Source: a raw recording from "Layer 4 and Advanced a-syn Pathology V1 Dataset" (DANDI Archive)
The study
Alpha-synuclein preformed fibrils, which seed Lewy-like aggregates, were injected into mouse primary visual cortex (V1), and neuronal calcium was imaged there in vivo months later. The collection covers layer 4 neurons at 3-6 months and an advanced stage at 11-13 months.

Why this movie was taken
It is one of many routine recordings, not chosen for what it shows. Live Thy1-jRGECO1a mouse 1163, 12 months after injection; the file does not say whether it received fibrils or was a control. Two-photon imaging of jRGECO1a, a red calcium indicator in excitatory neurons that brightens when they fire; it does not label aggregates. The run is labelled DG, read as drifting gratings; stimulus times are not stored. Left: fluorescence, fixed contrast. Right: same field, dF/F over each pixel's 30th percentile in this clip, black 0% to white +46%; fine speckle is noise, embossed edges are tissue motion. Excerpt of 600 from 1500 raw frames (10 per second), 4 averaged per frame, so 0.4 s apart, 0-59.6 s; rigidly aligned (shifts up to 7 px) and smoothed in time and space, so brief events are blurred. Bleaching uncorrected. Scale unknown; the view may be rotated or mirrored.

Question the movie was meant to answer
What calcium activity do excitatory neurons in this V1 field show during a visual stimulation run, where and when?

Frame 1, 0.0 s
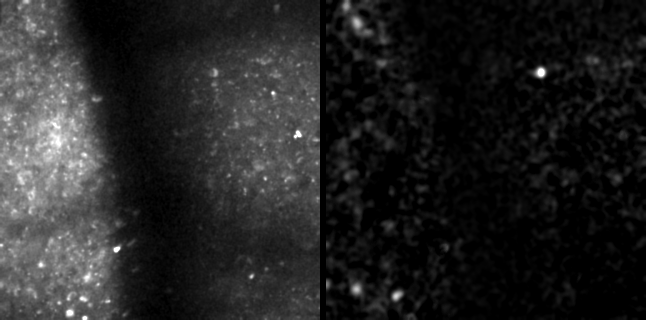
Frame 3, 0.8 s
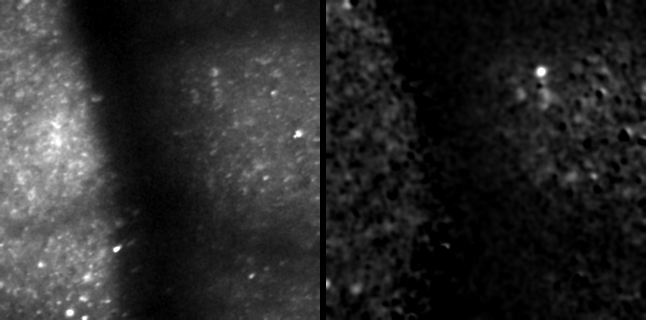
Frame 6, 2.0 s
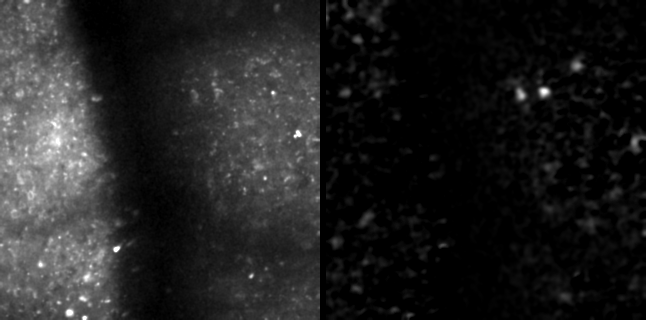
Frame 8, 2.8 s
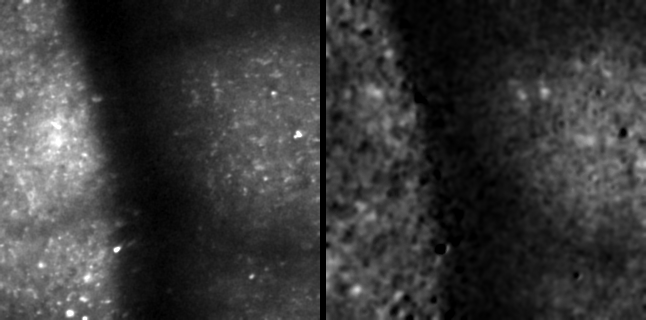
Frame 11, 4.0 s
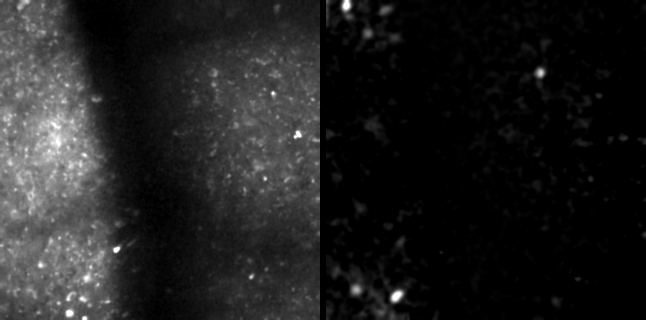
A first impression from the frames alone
One neuron or process fires once in nearly every 4 s cycle for seven cycles, mostly between the lifts, then falls silent. The notes place this source's bouts near 0, 4.4, 8-9.6, 12.6, 16-18, 20-22 and 25 s. Taken in order, these are about 4 s apart, matching the period of the diffuse lift but mostly offset from its peaks (3.2, 6.8, 11.2, 15.2, 18.8, 22.8 s). The sampled frames show it raised at 0, 0.8, 4.0, 4.8, 12.4, 16.8, 22.0, 24.4 and 25.2 s, and absent or faint at 1.6-2.0, 6.8, 11.6, 13.6, 15.2 and 23.6 s. The summary suggested it might be largely spontaneous; this spacing suggests the same clock paces it at another phase, as a cell driven by the other half of the stimulus cycle (onset versus offset, or the blank) could be. If successive cycles carried different gratings, responding in all seven would make it broadly tuned. It then makes no clear bout for over 30 s. Adaptation, a change of behavioural state, a change in the stimulus series, or a small focus shift when the tissue moved at 24-25 s could each explain the stop. Bout widths vary and 18.4 s overlaps a rising lift, so the locking is loose.

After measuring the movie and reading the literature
Off-beat visual cortex cell goes quiet mid-recording
One mouse visual cortex source brightened in seven bouts over 26 seconds, mostly while the surrounding tissue was dim, and then stayed nearly silent for over 30 seconds although it was still in view; its link to the four-second beat of the tissue is suggestive but not proven.

What could not be tested comes first: stimulus times, behaviour, a focus reference and the other 900 raw frames are unavailable, so neither the cause of the bouts nor of their end is known.

In visual cortex most tissue and many sources here brighten together every 4.0 s. All six movies show this beat, so it most likely is the stimulus cycle; that is an inference.

One source of 120 behaves differently. Seven bouts at 0.4, 4.4, 9.6, 12.8, 18.0, 22.0 and 24.8 s come from one spot. Its raw signal is lower at the lift than midway before it in 7 of 7 cycles, one only marginally, and its half-cycle offset is the same with or without background subtraction. With a half-decay of 110-180 ms, the indicator cannot explain that delay.

That one clock paces it is weaker. Intervals run from 2.8 to 5.2 s and peaks scatter over 0.33-0.80 of the cycle (p=0.27). A cell with its own fairly regular rhythm would match as well (p=0.07-0.23); segment permutation gives p=0.13. Against randomly timed bouts, antiphase survives correction for 38 active sources (p=0.03), but a link at any phase does not (p=0.10). Off-phase driving and spontaneous rhythm stand at about 50% and 40%.

The stop is firm: 55% of frames active before 26.4 s, none after 28 s. The structure stays: baseline 265 to 255, patch correlation 0.98. Fading adaptation fits poorly, because the last bout is the second largest.

Rechecking showed a group hint. Of early-active antiphase sources, 3 of 3 (this one included) fell silent, against 0 of 12 in-phase ones (p=0.002, found after the fact). Three off-phase sources were last strongly active at 25.6 s, with intact patches, so a small focus shift is less likely. Against this: the early-only rule partly forces a shared end; two further off-phase sources have late events and weak raw dips; turnover in the field is symmetrical (6 early-only, 6 late-only of 55); and in the other movies 0 of 2 antiphase sources fell silent.

The averaging merges fast bursts but did not create the rhythm, and silence is shown only to 59.6 s. Cells suppressed by gratings are known, 1-5% in surveys cited by PMC7591255. Neither the record nor any paper found reports this source. Nothing links it to synuclein, since the mouse's treatment is unknown. It is one real single-source event of a familiar kind, with an unproven timing claim.

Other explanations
1. Spontaneous irregular rhythm of about 4 s, in antiphase by chance: about 40%. For: CV 0.24, Rayleigh p=0.27, permutation p=0.13, renewal p=0.07-0.23. Against: antiphase familywise p=0.03 against Poisson bouts.
2. Motion or focus making the bouts: under 5%. Sharpness r=0.12; bright neighbour r=-0.25.
3. Small z shift causing the stop: about 5%. Six early-only sources, spread over the field, all keep their patches (0.98-0.99) and baselines within 4%. Micron-scale shifts are not excluded.
4. Adaptation: weak; the last bout (0.69) is the second largest.
5. State or stimulus-series change silencing several off-phase sources: plausible, unproven. For: (72,216), (25,20) and (135,207) were all last above half maximum at 25.6 s, but a shared end is partly forced by the definition 'quiet after 28 s'. Against: (62,54) and (175,245) exceed half maximum later (56.4, 48.8 s); raw lift dips only 2 of 6 and 3 of 6 cycles in those two; overall turnover is symmetrical (6 early-only, 6 late-only of 55 active); 0 of 2 in another movie.
6. Subtraction artefact: rejected for this source (phase 0.50 at coefficient 0), but possible for (135,207) and (62,54), whose raw 4 s power is 0.05 and 0.01.

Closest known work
Nearest: PMC7591255 (opened by passages). It cites 1-5% suppressed-by-contrast neurons in earlier surveys, and gives the fraction suppressed by high-contrast gratings for each Cre line, excitatory included (Fig. 2d caption). Same: low during gratings, higher in blank. Differs: many trials, known stimuli, statistics. Left as new: only one cell's abrupt silence within a run, with structure preserved; not a new cell type.
PMC6119723 (opened by passages): review; such cells exist in mouse retina, thalamus and V1 (cites Niell and Stryker 2008, not opened).
PMC6181368 (opened by passages): Thy1-jRGECO1a grating responses and decay times in V1.
PMC8643497 (opened by passages): raised spontaneous activity in somatosensory cortex of fibril mice; different region, no gratings in passages read.
PMC7018721 (not opened; abstract): V1 coding despite trial-to-trial variability.

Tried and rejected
Rejected: saturation, residual drift, bleaching/lost structure, sharpness coupling, subtraction artefact.

Processing: four-frame averaging plus 1-2-1 smoothing blurs events to about 1 s and merges fast bursts, so bouts may be several transients; it cannot invent a 4 s antiphase, since the Poisson null included the same 1-2-1 smoothing. Rigid alignment leaves <=0.5 px. The excerpt (600 of 1500 frames) means 'silent' holds only to 59.6 s, and the first bout began before the clip. The 30th-percentile baseline does not decide the stop: raw values show it.

Uninformative: circular shifts of a periodic reference (rank 0.22); 7 active of the first 7 of 15 cycles, p=0.00016, chosen after seeing the trace. Positive control: the measure finds 41 in-phase sources here.

